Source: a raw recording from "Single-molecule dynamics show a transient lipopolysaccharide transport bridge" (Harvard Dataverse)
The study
The authors label one subunit of the machine (LptA, B, C, D or E), which carries LPS from the inner to the outer membrane, and film single molecules in bacteria (inferred to be live Escherichia coli) by TIRF, which lights only the cell side next to the coverslip. Recordings serve for tracking (0.1 s per frame) or spot lifetimes (slower).

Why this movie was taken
It is one of several recordings of labelled LptB, the cytoplasmic ATPase of the inner-membrane complex, in cells carrying an arabinose-inducible LptC-LptA fusion; here induced (concentration unknown), with uninduced controls elsewhere. The strain (LT116; file says LT16) and labelled subunit are inferred. Yellow to white: LptB (dye unknown). Blue: cell bodies from one inverted phase-contrast still taken about 15 s earlier and repeated in every frame, so it cannot show change and may be offset. 150 frames, 0.10 s apart, 0 to 15.2 s, the start of a 41 s recording; no stimulus during it. Cropped 30.7 µm square, 0.080 µm per pixel, smoothed, static background subtracted, fixed contrast, no bleach or drift correction. Spots may bleach, blink or leave the lit zone; some may be dye on the glass. Brightness and spot counts are not comparable between movies.

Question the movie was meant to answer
How do labelled LptB molecules move or stay in place when the LptC-LptA fusion is induced?

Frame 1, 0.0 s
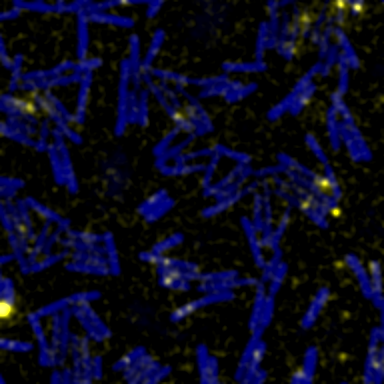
These rod-shaped bacteria, probably live E. coli lying in small clusters, must keep supplying their outer membrane with LPS made at the inner membrane. In E. coli, other work shows that two LptB ATPases sit on the cytoplasmic face of LptF and LptG. ATP binding and hydrolysis drive LPS out of the inner membrane and through LptC onto a periplasmic bridge of LptA, which passes it to LptD and LptE in the outer membrane. LptB never touches the bridge, but its motion can report on it: a complex docked to the slow-moving outer-membrane partner should stay put, whereas an unbridged complex should drift within the inner membrane. Inducing the LptC-LptA fusion covalently links two bridge parts, and the recording asks whether LptB then stays or wanders.

At the start, only some cells show distinct LptB spots, several beside fainter, extended haze that could be out-of-focus, moving or overlapping molecules. Many cells show none, which probably reflects sparse labelling and the thin lit zone rather than absence of machines. Spots on bare glass may be stray dye, and the very bright one beside a cell is probably more than one molecule. One frame cannot separate docked from diffusing LptB; persistence in place will.

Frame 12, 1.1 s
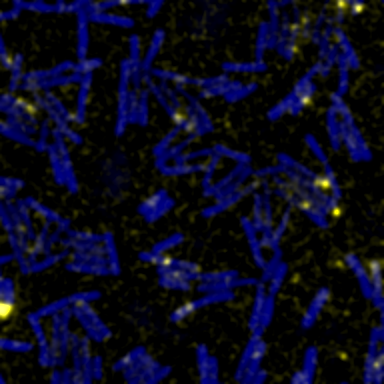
Two behaviours of LptB are emerging: some molecules hold their place while others wander or lose a recognisable position. In the crowded cluster right of centre, two LptB spots of unequal brightness stay where they were throughout 1.1 s, as does one in the cluster above centre. An untethered inner-membrane complex diffusing at about 0.1 µm²/s (an assumed, plausible value) would typically wander over half a micrometre in that time, so these LptB molecules look confined. Docking through a bridge to the outer membrane would explain this, but so would a stuck or aggregated complex. The spot just off that cluster's edge is equally still and may simply be dye on glass, so stillness alone is not proof.

The small compact block of cells left of centre shows the contrast. A bright LptB signal there shifts about half a micrometre along the cells between 0.4 and 0.7 s while it dims, then brightens again nearby at 1.0 s. That is the pace expected of an unbridged complex, although two molecules lighting in turn could mimic it.

In the small cluster below centre, one LptB spot fades while another about 1.6 µm away brightens. Both sites had signal at the start, so this need not be one molecule travelling.

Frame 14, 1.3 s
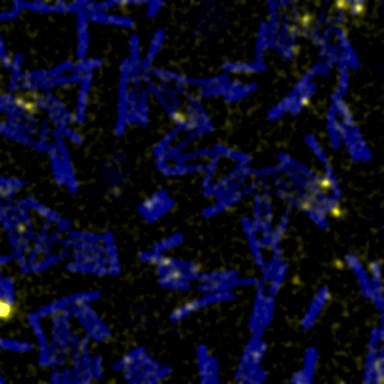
Most of the distinct LptB molecules stay put over these 0.2 s, but this is too short to tell docking from drift: at the 0.1 µm²/s assumed earlier, a free membrane complex would typically move only about 0.3 µm, roughly a spot's width. The useful evidence is which molecules keep a recognisable signal. In the cluster right of centre, the brightest LptB spot holds its place while a weaker signal about half a micrometre beside it fades, so two molecules were probably overlapping there. The dimmer spot called stationary earlier drops by about a third, in place rather than along a path, and does not go dark, so it is a fluctuation of a molecule that is still held, with no sign of release.

Near the top-right clusters, LptB signal blurs and then sharpens into one spot, which could be mobile molecules or flicker. Some haze could also be LptB free in the cytoplasm, since a soluble protein would smear within one exposure.

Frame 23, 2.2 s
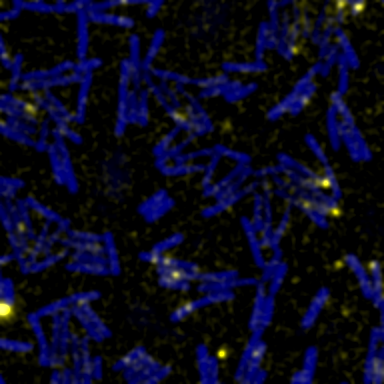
LptB in the cluster right of centre is still held in place, and the evidence for confinement is stronger. Its brightest spot has kept its position for 2.2 s, long enough for a free membrane complex at the assumed 0.1 µm²/s to wander about 0.9 µm. The dimmer LptB nearby varies in brightness from frame to frame but never goes dark and never leaves its site, so it too is a stationary molecule. A bridge to the outer membrane would hold both, but aggregation could too.

Other LptB signals change without a visible path. In the lone small group below the top-right clusters, one stays put and bright until 2.0 s, then falls to about half and remains lit at the same place, so it has neither bleached fully nor been released. In the top-right clusters, one fades while another about 2.5 µm away brightens; both were present together, so this is not one molecule travelling.

A bright spot appearing beside a cell at 2.2 s, outside its outline, is probably dye landing on glass.

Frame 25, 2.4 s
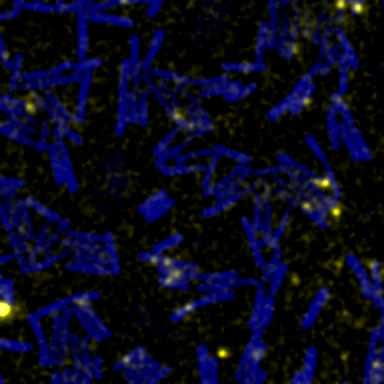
LptB continues to show both behaviours: a few molecules stay held while others lose a recognisable position within 0.2 s. In the cluster right of centre, the brightest LptB keeps its place and the dimmer one is clear at its old site, which adds to the case for a stationary molecule.

The second LptB signal about half a micrometre beside the brightest one, which had faded at 1.3 s, is again clear at its old place and strengthens by 2.4 s. It keeps returning to one site, so a held molecule of varying brightness fits better than a mobile one passing.

In the small cluster below centre, a compact LptB spot spreads into a broader patch, as membrane diffusion or overlapping molecules could produce.

Off the cells, the spot seen at 2.2 s stays put, consistent with dye stuck to glass, while another near a cell tip dims by about a third in place. If that too is stray dye, dimming alone is no evidence that LptB has left a bridge.

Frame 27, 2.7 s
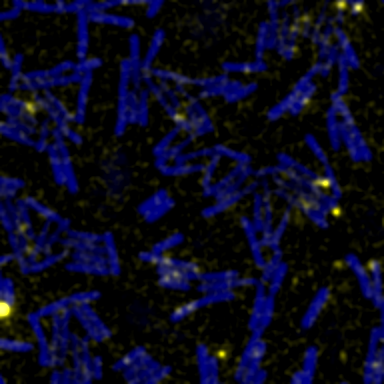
LptB remains divided between held and unresolved molecules, with no clear switch from one state to the other. In the cluster right of centre, the brightest LptB still keeps its place, extending its confinement to 2.7 s. The signal half a micrometre beside it weakens and then returns at the same site, which favours a stationary neighbour of varying brightness over a mobile molecule passing by. The dimmer LptB nearby stays compact until 2.6 s, then falls to about half without leaving its site, which is not evidence that its bridge broke.

In the slender cell below the central cluster, two LptB signals about 0.9 µm apart have been present since the start, and both keep their places. Their changing relative brightness makes the pair look longer or shorter, so no diffusion along the cell is needed to explain it.

The small group below the top-right clusters still shows a compact LptB signal at the site that dimmed at 2.0 s, so that molecule was neither bleached nor released.

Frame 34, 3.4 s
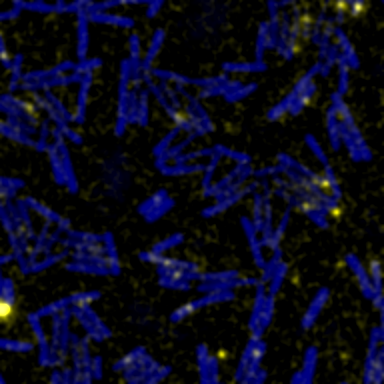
LptB in the cluster right of centre remains confined rather than drifting in the inner membrane. The brightest molecule has now held its place for 3.4 s, when the assumed free complex would typically wander about 1.2 µm. Its neighbour half a micrometre away peaks at 3.0 s and then weakens to 3.4 s without a visible path, while the dimmer LptB farther into the cluster stays lit at its old site, fluctuating around a steady level. That strengthens the case for a held molecule.

The LptB signals in the cluster above centre and in the small group below the top-right clusters also keep their places. Docking through a bridge fits all of these, though aggregation is not excluded.

A probable dye spot on the glass near the bottom also dims and recovers in place, showing that flicker needs no change in a bridge. In the slender cell, the two neighbouring LptB molecules stay put while their relative brightness varies, so no travel is resolved there.

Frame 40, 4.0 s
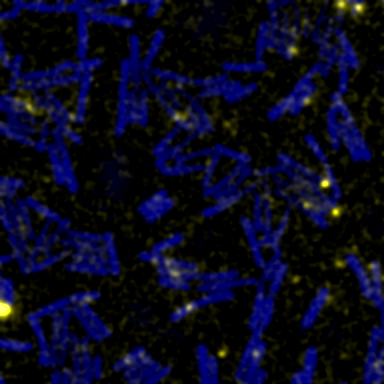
LptB still shows a held population, with mobile or intermittent signal around it, and one held signal now ends abruptly. In the cluster right of centre, the molecule half a micrometre beside the brightest spot is bright again at 3.8 s and gone by 4.0 s, with no path away. Such a sharp loss suits bleaching or a long blink of one or very few dyes, though release into fast diffusion is possible. The brightest LptB has kept its place for 4.0 s, and the dimmer one blurs at 3.5 to 3.6 s without leaving its site. LptB in the cluster near the left edge and in the one above centre also stays put, so confinement is not peculiar to one cluster. A bridge fits all of these, though aggregation remains possible.

The isolated rod below that right-hand cluster is a useful contrast. A faint, broad signal brightens near one pole at 3.5 s, is gone from there by 3.6 s, and a weaker glow appears near the other pole at 3.8 s, over 2 µm away. A membrane complex at the assumed 0.1 µm²/s would typically cover only about 0.35 µm in that time, so separate molecules, fast soluble LptB or noise are likelier.

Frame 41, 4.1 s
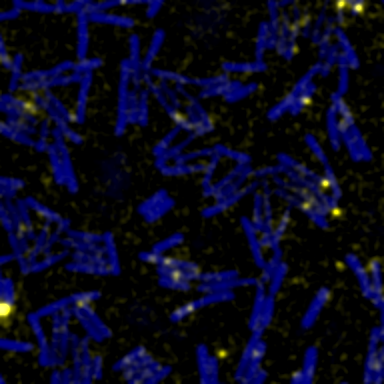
The held LptB molecules stay where they were, but 0.1 s adds almost nothing to the case for docking: at the assumed 0.1 µm²/s, a free membrane complex would typically move only about 0.2 µm, less than a spot's width. In the cluster right of centre, the dimmer LptB remains compact over the cell bodies. The brightest spot is also still, but it sits at the edge of a narrow gap between cells. Earlier notes were too confident in calling it LptB; with a possibly offset outline, it could be dye on glass.

The diffuse signal is more informative. In the paired cells above that cluster, a faint glow spanning more than a micrometre strengthens within one frame, too broad for one membrane molecule at the assumed speed. Several molecules, faster soluble LptB or noise are likelier. In the small cluster below centre, a broad patch resolves into separate spots, suggesting that the earlier spread included overlapping, flickering LptB molecules rather than one diffusing molecule.

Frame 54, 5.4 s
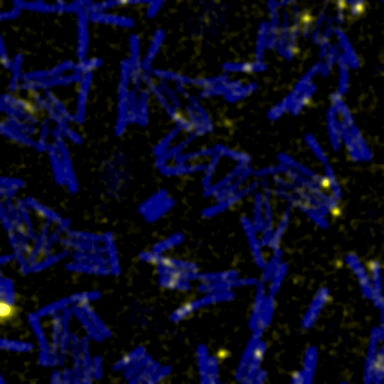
LptB still has molecules held in place, and two compact signals switch on without a visible approach. In the right-hand cluster, the dimmer LptB stays lit at one site through this 1.3 s, when a free complex at the assumed 0.1 µm²/s would typically wander about 0.7 µm, and blurs at 5.4 s without going dark, so release is not shown. LptB in the cluster above centre and in the small group below the top-right clusters also stays put.

The two signals, one midway along a short rod below the top-right clusters and one within those clusters, brighten sharply by 5.2 s and remain at 5.4 s. Neither place is new: the one within the clusters was bright at 0.1 to 0.7 s and 1.3 to 1.5 s, and the rod carried a weak signal near 1.4 s and from 2.4 to 3.0 s. A drifting complex could have been captured at a persistent outer-membrane partner, but a dark molecule blinking on fits at least as well; 0.2 s is too short to show docking.

The glow in the paired cells weakens and returns irregularly, with no directed travel.

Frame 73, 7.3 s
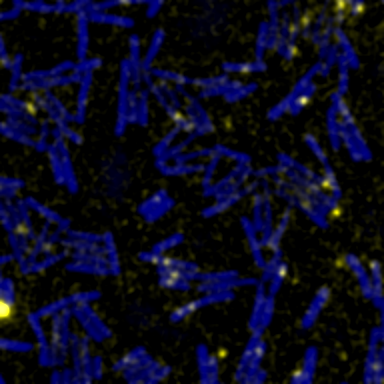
LptB remains mostly confined, and one of the two newly lit signals from the last note now looks held rather than passing. The signal midway along the short rod below the top-right clusters flickers but is back within about 0.2 µm of its old site after 1.9 s, when a free complex at the assumed 0.1 µm²/s would typically wander about 0.9 µm. Its companion inside those clusters persists until about 7.1 s, then weakens beside a second signal, with no path linking them. In the small group nearby, LptB is bright again at the site where it dimmed, arguing against release or permanent bleaching.

In the right-hand cluster, the dimmer LptB is still lit at its old site after 7.3 s, with a scatter of only about 0.03 µm, and the brighter spot dims and recovers in place.

A new LptB signal appears near one cell's pole at 6.8 s, is compact by 6.9 s, weakens slightly and is brightest at 7.3 s. A drifting complex might have docked there, but blinking on or entry into the lit layer fits equally.

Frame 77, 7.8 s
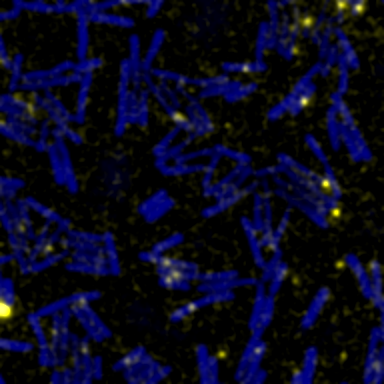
LptB in the right-hand cluster loses one of its steadiest signals. The dimmer molecule, lit at one site for 7.3 s while a free complex at the assumed 0.1 µm²/s would typically wander about 1.7 µm, is gone by 7.4 s and stays dark to 7.8 s, with no path away. So abrupt a loss after such stillness suits bleaching of one or very few dyes, though release or a long blink is not excluded. The cluster's two brighter spots stay put.

The possible capture at a cell pole now looks weaker. The signal there drops by about half at 7.4 s and remains only a faint spot to 7.8 s, so it was not a lasting bright docking, though a molecule could still be bound.

Where the V-shaped cells meet, LptB signal strengthens at 7.5 to 7.7 s and then fades in place. This could be a brief pause, a blink or overlapping molecules.

The signal midway along the short rod still holds its place 2.6 s after it brightened, when a free complex would typically wander about 1 µm. That supports confinement, by a bridge or by aggregation.

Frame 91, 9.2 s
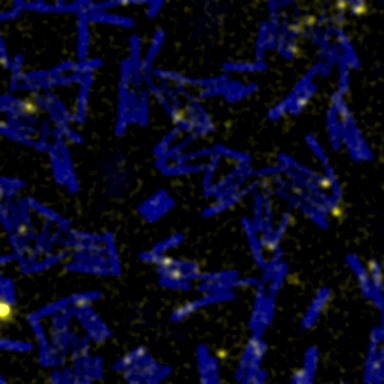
LptB in the short rod below the top-right clusters ends its visible stay here. It dims at 8.6 to 8.7 s, is bright again at 8.8 s, about 3.6 s after it lit, and is gone by 9.0 s, with no path away; a free complex at the assumed 0.1 µm²/s would typically have wandered about 1.2 µm. Bleaching, a long blink or leaving the lit layer explains this as well as release from a bridge.

In the paired cells near the bottom, one LptB signal holds its place while a second, appearing at 8.3 s about 1 µm away near the pole, moves. It shifts steadily by about half a micrometre along the cell between 8.3 and 8.9 s, remaining a separate spot. That is the pace of a free membrane complex, so held and mobile LptB probably lie side by side, though overlapping molecules lighting in turn are not excluded. Both weaken by 9.0 s.

Where the V-shaped cells meet, LptB signal returns at 8.6 s and again from 8.8 s at the site that lit at 7.5 to 7.7 s, favouring a held, flickering molecule. The right-hand cluster's two bright spots stay put.

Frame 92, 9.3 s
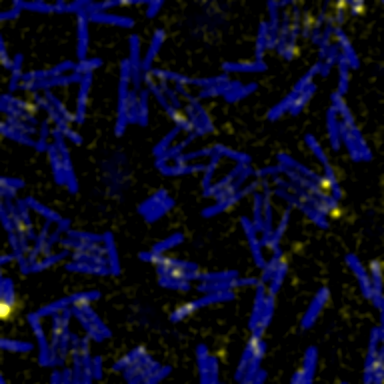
LptB in the small group below the top-right clusters, held at one site for over 9 s, leaves that site here. It had fallen to about half by 9.2 s, and by 9.3 s the old site is dark while a weaker LptB signal sits about half a micrometre away within the same cells. One complex slipping its hold would need to move faster than the assumed 0.1 µm²/s, which gives only 0.2 µm per frame, so bleaching of the held molecule beside a dimmer neighbour is at least as likely. It is still the best candidate so far for a change from held to mobile.

Where the V-shaped cells meet, the recurring LptB signal fades sharply while a weak one appears at a cell edge about 1.5 µm away, too far for one membrane molecule. The new signal is no stronger than patches on bare glass, so it may be background flicker.

LptB also dims in place near the left edge. Two probable dye spots on glass behave alike: one near the bottom dims and one off a cell tip is fully dark at 9.2 to 9.3 s, so fading alone shows no bridge letting go. The right-hand cluster's two bright spots hold their places.

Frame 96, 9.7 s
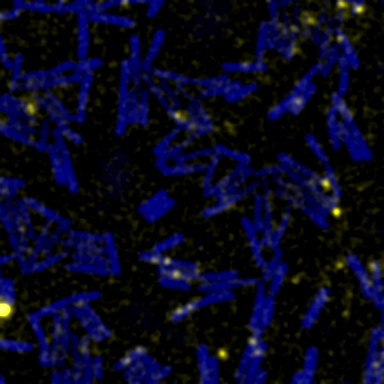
LptB remains held at several sites, and one signal that seemed lost probably comes back. Midway along the short rod below the top-right clusters, a weak LptB signal returns at 9.6 to 9.7 s, close to where one went dark by 9.0 s. If it is the same molecule, that loss was a long blink or a brief exit from the lit layer. A different molecule binding there remains possible.

In the small group nearby, the site held until 9.1 s stays dark. The weaker LptB signal that appeared about half a micrometre away keeps roughly that new place to 9.7 s, so the loss at the old site was not a simple dimming.

LptB in the cluster above centre and the cluster near the left edge flickers in place, fitting stationary molecules better than undocking. Near the bottom, an elongated LptB signal in the paired cells becomes two spots about 1 µm apart, the same two molecules overlapping at 9.3 s.

The weak cell-edge signal near the V-shaped cells is gone by 9.4 s, while the spot on glass off a cell tip, dark at 9.3 s, relights in place, supporting flicker without any change in a bridge.

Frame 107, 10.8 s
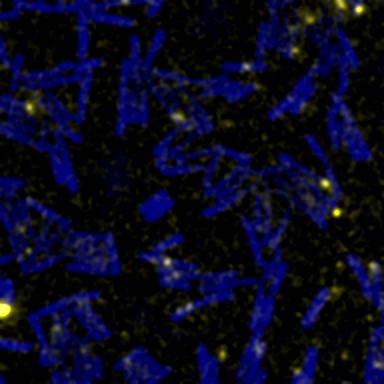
LptB stays held at most persistent sites, but two signals now move as a free complex might. In the small group below the top-right clusters, the weak LptB signal shifts back along the cell by about half a micrometre between 9.9 and 10.4 s, brightens within 0.2 µm of the site held until 9.1 s, and largely fades by 10.8 s. A free membrane complex at the assumed 0.1 µm²/s would typically move about 0.45 µm in that time, so this could be a complex drifting and pausing at a partner, or two molecules of changing brightness.

In the paired cells near the bottom, the LptB signal near the pole moves about 0.4 µm toward its neighbour between 9.8 and 10.2 s, until the two blur together. The lower site was lit at 9.7 s and keeps its place, so this is a mobile molecule approaching a held one, or closely spaced molecules flickering, rather than one molecule crossing between sites.

Midway along the short rod, LptB is clear again near its old site from 9.8 s onward, which favours a long blink over release. In the right-hand cluster both bright spots stay put.

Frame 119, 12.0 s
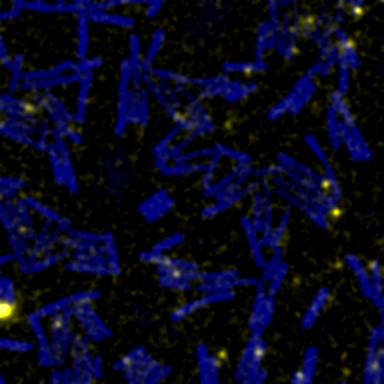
LptB near the bottom now resolves into one held and one wandering source. In the paired cells, the lower signal dims at 11.2 s and then recovers in place. Signal also reappears toward the upper pole at 11.0 s and weakly at 11.4 to 11.6 s, with the lower one still present, so nothing has simply moved down the cell. The upper signal returns about half a micrometre from where it was at 9.7 s, which fits a mobile molecule, or different ones, better than a second fixed site.

In the slender cell below the central cluster, one of the two neighbouring LptB signals, in place since the start, ends abruptly by 12.0 s with no path away, while its partner stays. Bleaching or a long blink fits best.

In the small cluster below centre, one LptB site fades while another about 1.2 µm away sharpens, with both lit at 11.6 s. In the top-right clusters, a long-held LptB signal is lost by 11.6 s and another appears about 3 µm away by 11.8 s, too far for one membrane molecule at the assumed speed.

Midway along the short rod, LptB remains within about 0.3 µm of its 10.8 s position, extending the case for confinement.

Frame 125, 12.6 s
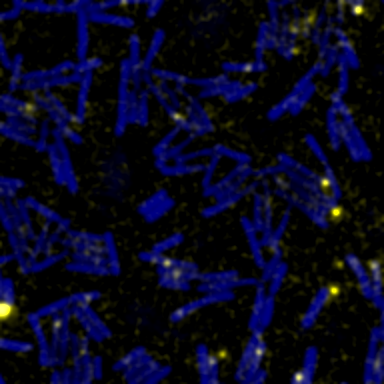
LptB mostly stays held, and the clearest newcomer lies beside a cell rather than clearly inside one. Just off the upper pole of the isolated rod, a faint patch at 12.1 s becomes compact at 12.2 to 12.3 s, then brightens at one site through 12.5 s and remains at 12.6 s. Weaker flashes had already appeared at this same spot from 10.6 to 11.0 s and near 11.6 s, so something may have been visiting it before it settled. One dye switching on should step up within about a frame, so this slower rise suggests settling toward the glass or more than one molecule. The spot lies about 0.4 to 0.6 µm off the outline, so stray dye is likelier than polar LptB unless the outline is locally offset. It has not lasted long enough to show docking.

Where the V-shaped cells meet, LptB signal peaks again at 12.4 s and fades by 12.6 s, near where it recurred earlier, adding modestly to the case for a flickering molecule. In the small cluster below centre, both LptB sites are lit together at 12.6 s, about 1.2 µm apart, confirming two sources. LptB midway along the short rod stays put.

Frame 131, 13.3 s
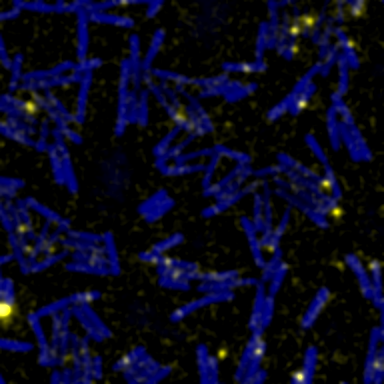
LptB mostly stays held while other signals come and go, and the newcomer beside the isolated rod proves short-lived. That one stays at its site just off the upper pole, dims at 12.9 s, brightens again at 13.0 s, collapses by 13.1 s and is gone by 13.2 s. About a second of visible stillness does not establish docking. The abrupt loss with no visible path fits bleaching, blinking or detachment of stray dye, or a polar LptB leaving the lit layer.

In the open network of cells near the left edge, a brief LptB signal emerges by 13.1 s and remains at 13.3 s, nearly 3 µm from one that has held its place since the start. They are separate molecules; the newcomer may be captured or simply blinking on. In the top-right clusters, two neighbouring LptB signals sharpen by 13.0 s and mostly persist.

The small group below those clusters lights up again at 13.3 s, about 0.4 µm from the site held until 9.1 s, so it need not be the same docking place. LptB signal also recurs where the V-shaped cells meet, consistent with flicker at a held site.

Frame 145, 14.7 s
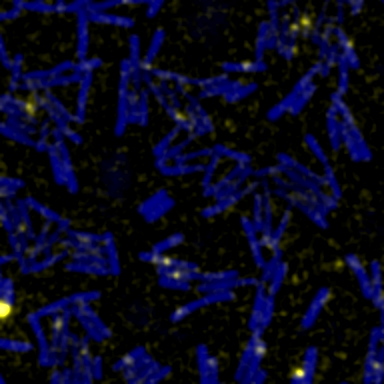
The right-hand cluster loses both of its longest-held signals within about 0.2 s, and neither leaves a path. The one just off the cluster's edge dips at 14.2 s, recovers at 14.3 s and is gone by 14.4 s; the one at the gap between cells persists to 14.4 s and is gone by 14.5 s. Both had stayed within a few hundredths of a micrometre for about 14 s, when a free complex at the assumed 0.1 µm²/s would typically wander about 2.4 µm, so whatever carried them was immobile. Abrupt loss suits bleaching or a blink of one or very few dyes, making an aggregate of many labelled LptB less likely. The probable stray dye on glass near the bottom also vanishes by 14.7 s, so these losses do not show bridges breaking.

Where the V-shaped cells meet, LptB stays lit from 13.5 to 14.6 s, then blurs, its longest clear stay recently. In the small cluster below centre, both LptB sites sharpen together again, supporting two held, flickering molecules.

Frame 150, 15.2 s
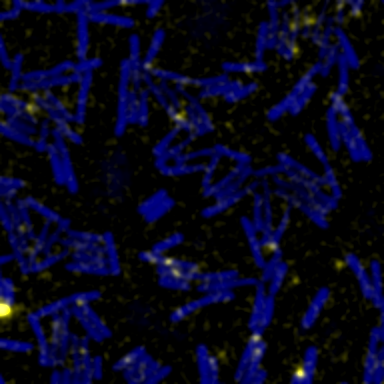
LptB ends this stretch much as it began, mostly recurring at fixed sites rather than travelling. Where the V-shaped cells meet, diffuse LptB signal tightens into a bright spot by 15.0 s and stays through 15.2 s, close to where it has lit before. This could be one molecule settling, but a held molecule brightening fits equally.

In the paired cells near the bottom, LptB near the upper pole sharpens by 14.9 s, weakens and returns at 15.2 s, while a lower signal persists about 1 µm away. That confirms two sources, of which only the lower has kept one place throughout.

The right-hand cluster's two long-held signals stay dark, favouring bleaching or a long blink, though release remains possible. The probable glass dye lost at 14.7 s returns weakly in place from 14.9 s, and two other spots on bare glass hold still, so neither loss nor immobility can prove anything about a bridge by itself.

Overall, the trackable LptB looks mostly confined, with a few signals that wander at membrane-like speed, and faster molecules would blur into haze. Without the uninduced control, this cannot be credited to the LptC-LptA fusion.

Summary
LptB is the ATPase that powers LPS extraction from the inner membrane into a periplasmic bridge. A bridge docked to slow outer-membrane partners should hold LptB still, whereas an unbridged complex should drift. In E. coli, another inner-membrane protein, TolA, does lose its mobility when a protein bridge couples it to outer-membrane proteins [PMC5852019]. Most trackable signals here held fixed sites. In the clusters above centre and near the left edge, LptB keeps its place from 0.0 to 15.2 s with a scatter of about 0.03 µm, when a free complex at the assumed 0.1 µm²/s would typically wander about 2.5 µm.

Many held signals ended abruptly with no path: in the right-hand cluster at 4.0, 7.4, 14.4 and 14.5 s, the last two possibly dye. Midway along a short rod, LptB was clear from 5.2 to 8.8 s, went dark, then returned from 9.6 s. A few signals moved by about half a micrometre within a second: in the compact block left of centre at 0.4 to 0.7 s, in the paired cells near the bottom at 8.3 to 8.9 s, and in the small group below the top-right clusters after 9.2 s. Haze filling whole rods may hide faster LptB.

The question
The movie answers this partly. With the fusion induced, most trackable LptB stays put for seconds, and a minority wanders at roughly 0.1 µm²/s, the speed expected of a free membrane complex. Among signals followed for at least 0.6 s, about one in six moved measurably.

The movie does not show what holds LptB: a bridge, an aggregate and sticking look alike, and dye on glass also stays still. Single-step losses argue against large aggregates. Nor does it give a bound lifetime, because disappearances may be bleaching or blinking. This movie alone cannot say whether the fusion changes LptB's behaviour. Two uninduced recordings, followed in the same way, had about a third of signals moving, against about 8 to 20% in four induced ones. That fits the fusion holding more LptB in place, but the fields, signal levels and amount of stray dye differ, and the gap narrows when only the brightest signals are counted.

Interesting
1. In the small group below the top-right clusters, LptB held for 9.1 s, then the site darkened by 9.3 s while a weaker signal appeared half a micrometre away. That signal moved back and brightened within 0.2 µm of the old site at 10.4 s. It could be release, drift and recapture, or a bleached molecule beside a mobile neighbour; confidence in the motion is moderate, in the cause low. Co-imaging LptD would show whether the site is an outer-membrane partner.

2. LptB goes dark and relights at the same site, as in the short rod between 9.0 and 9.6 s. This is probably blinking, but successive complexes could dock at one persistent partner. The spot on glass off a cell tip also goes dark at 9.2 to 9.3 s and relights, so blinking of the dye alone can do this. Comparing dark times across laser powers and in fixed cells would help.

3. Cells differ: some carry fixed spots throughout, while the compact block left of centre shows only brief, wandering signals and the paired cells above the right-hand cluster mostly diffuse glow. Arabinose induction can vary between E. coli cells, so the fusion level may differ; I am guessing. A second label on the fusion would show whether its level predicts LptB confinement.

